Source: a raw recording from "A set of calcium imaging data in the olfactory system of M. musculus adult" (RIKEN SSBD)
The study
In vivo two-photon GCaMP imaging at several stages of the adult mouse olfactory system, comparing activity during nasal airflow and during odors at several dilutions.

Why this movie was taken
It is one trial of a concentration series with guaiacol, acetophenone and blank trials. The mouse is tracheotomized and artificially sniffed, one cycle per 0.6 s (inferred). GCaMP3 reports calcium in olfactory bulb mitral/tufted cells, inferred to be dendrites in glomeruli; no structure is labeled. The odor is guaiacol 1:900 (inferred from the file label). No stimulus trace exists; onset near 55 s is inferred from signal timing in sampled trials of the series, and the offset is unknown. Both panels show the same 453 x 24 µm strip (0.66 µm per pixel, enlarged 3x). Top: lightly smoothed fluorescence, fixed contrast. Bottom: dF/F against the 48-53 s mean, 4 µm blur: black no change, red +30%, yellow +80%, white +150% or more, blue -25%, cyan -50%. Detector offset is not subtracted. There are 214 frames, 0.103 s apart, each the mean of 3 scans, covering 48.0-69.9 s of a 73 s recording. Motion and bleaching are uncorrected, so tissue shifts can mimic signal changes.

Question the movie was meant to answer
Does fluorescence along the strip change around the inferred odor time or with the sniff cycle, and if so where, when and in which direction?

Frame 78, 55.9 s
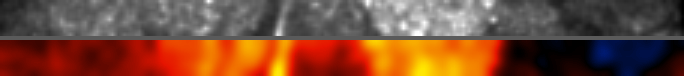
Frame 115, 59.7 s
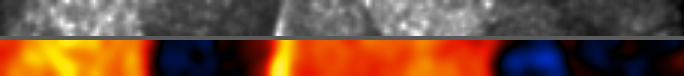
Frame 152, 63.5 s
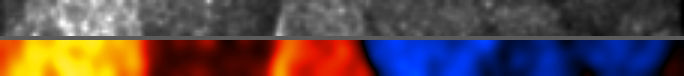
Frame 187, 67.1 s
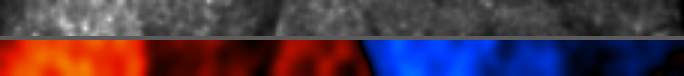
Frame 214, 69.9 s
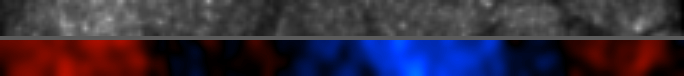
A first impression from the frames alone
Middle glomerulus slides from strong excitation into long-lasting suppression below its airflow level. Seen: the middle peaks near 85% at 56.7 s and falls steadily through about 20% at 60.4 s to near average at 61.7 s. It then drops to 24% below and stays 20-29% below to the end with a small rhythm, while neighbouring patches recover. The decline was already reaching baseline before the fast drop, so the drop may partly continue a process begun during odor. Earlier notes: 1:300 guaiacol switches it off sooner, 1:2700 later with recovery, and acetophenone suppresses it with almost no excitation. Inference: the same glomerulus receives odor excitation plus slower inhibition or input block that grows with dose and outlasts odor. Receptor antagonism or sensory-neuron depolarization block are less tested options.

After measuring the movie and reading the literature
Odor excites a glomerulus, then nearly silences it
In one mouse, a patch of the olfactory bulb was first excited by guaiacol and then fell below its resting brightness and lost most or nearly all of its sniff rhythm, in all three single trials at different strengths, soonest at the strongest.

The cause is untested: only mitral/tufted dendrites were imaged, once per condition, in one mouse.

Before odor, the middle territory follows each artificial sniff, swinging by 11.5% of baseline every 0.6 s. Guaiacol 1:900 raises it to about 71%; it slides down during odor, crosses zero at 61.7 s and ends near -25%. The first reader is right, except that it lifts to about -17% at 63-66 s before deepening again. Shift is at most one pixel, the edges are sharp, and neighbors processed identically keep their rhythm, so averaging or motion does not explain it.

As the mean falls below baseline, the sniff rhythm shrinks too. At 1:900 it is reduced to 3.0%; at 1:300 and just after odor at 1:2700 it is almost gone (0.5-0.7%) and later returns. Brightness also lies below the troughs between normal sniffs, suggesting lost tonic activity (inference). GCaMP3 may hide weak residual activity at this floor.

The switch comes at 58.5, 61.7 and 62.0 s for 1:300, 1:900 and 1:2700. Only 1:300 clearly precedes the inferred odor end; the other two differ by half a sniff. Persistence is not dose-ordered, and dose is confounded with trial order.

Of 14 territory-trials excited above 20%, 5 later fell below -15% with rhythm at or under 20% of baseline: the middle in all three guaiacol trials, and two right-hand patches under acetophenone. Nine did not, including the left patch with peaks of 82-98%. So size of excitation does not predict silencing, and any rule is limited to certain glomerulus-odor pairs. Acetophenone also silenced the middle with almost no excitation, which fits inhibition or receptor antagonism at least as well as block.

The blank is a caution: it excites this patch alone and leaves a -13% undershoot, with rhythm at 68% of baseline or more. About half of the depth may therefore not need guaiacol.

Differently timed silencing beside excited, rhythmic neighbors favors a process private to each glomerulus, though an unexcited right patch at 1:900 also loses most of its rhythm, so lateral inhibition contributes or competes. I favor loss of sensory input at about 45%, with inhibition inside the glomerulus next.

The nearest paper opened, PMC8059884, shows concentration-dependent adaptation and M/T suppression tracking reduced glutamate. What remains is loss of the airflow rhythm after excitation, with earlier onset at the strongest dose. The probable source paper and Lecoq 2009 could not be read, and either may contain it. Imaging axons and dendrites together with randomized, repeated doses would decide.

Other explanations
1. Slow inhibition within the glomerulus (periglomerular GABA, or GABA-B on axon terminals): about 28%. For: confined, delayed, reversible, and could act without excitation (acetophenone). Against: must remove nearly all airflow-locked signal for up to 13 s; dual imaging found little M/T suppression without reduced glutamate, though presynaptic inhibition also lowers glutamate.

2. Lateral inhibition from excited neighbors: about 12%. For: at 1:900 the right patch, hardly excited (7%), falls to -15% with rhythm 24% of baseline. Against: sharp edges, an unsuppressed neighbor at 1:300.

3. Receptor antagonism or inverse agonism: about 9%; more plausible for acetophenone on the middle patch, which shows no real excitation. For guaiacol, strong excitation comes first. Odor antagonism in mouse sensory neurons is established.

4. Valve, solvent or contaminant effect as the whole cause: about 4%. The blank excites only this patch (38%) and leaves a -13% undershoot, about half the depth at 1:900, but rhythm stays at 68% of baseline or more. Carry-over on the blank line is possible (inference).

5. Motion, focus, bleaching or display scaling: about 2%.

Across the biological rivals, trial order rather than dose could set the timing: files run 1:300, 1:900, 1:2700. Not excluded.

Processing: averaging 3 scans gives 0.103 s frames, about 6 per sniff, so it cannot erase a 0.6 s rhythm; the same processing shows full rhythm in neighboring patches at the same instants. The 48-53 s reference sets where zero lies but not the rhythm loss. The narrow strip is a single plane and may miss part of each glomerulus. The excerpt ends at 69.9 s, so 'long-lasting' means at least 8 s at 1:900.

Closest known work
Nearest opened: PMC8059884. Same: concentration-dependent adaptation, biphasic (3.5% of pairs) and suppressive glutamate, M/T calcium suppression tracking it. Differs: 2-4 s odors; the passages read do not describe loss of the airflow rhythm after excitation or its timing by dose. That is all that is left as new here.

PMC6666444, Lecoq 2009 (tried, not in the open collection; known only from its title and citing papers): peripheral adaptation coding high concentration in glomeruli. Could make this ordinary.

PMC4585128 (opened): M/T glomerular habituation assigned to the periphery; 30% weaker later responses, no sub-baseline silence in the passages read.

PMC11908152 (opened): rising-then-falling dose response in sensitive M/T glomeruli, explained by inhibition and stated not to be rapid adaptation.

PMC8474650 (opened): rare M/T glomeruli with off activity then suppression (2/500) or polarity change with repetition (18/500).

PMC7335155 (opened): odor antagonism in sensory neurons. PMC5890244 (opened): excitation and inhibition in M72 sister M/T cells, first sniff only.

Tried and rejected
- 'Strong drive silences any glomerulus': rejected, 9 of 14 excited territory-trials were not silenced.
- 'Rhythm abolished' in the main movie: rejected, it falls to 20-40% of baseline.
- Dose-ordered persistence: rejected.
- Motion or focus: at most 1 px.
- dF/F from the gray panel: rejected, a black level is subtracted (add-back 0.16-0.28), which overstates changes (peak about 104%); the color panel was decoded instead.
- Spatial wave of switch-off: none consistent; spread about 0.1 s at 1:900, 0.4 s at 1:300.
- A further replicate (_3.avi) was not available.
- Searches for mouse depolarization block gave no direct match.

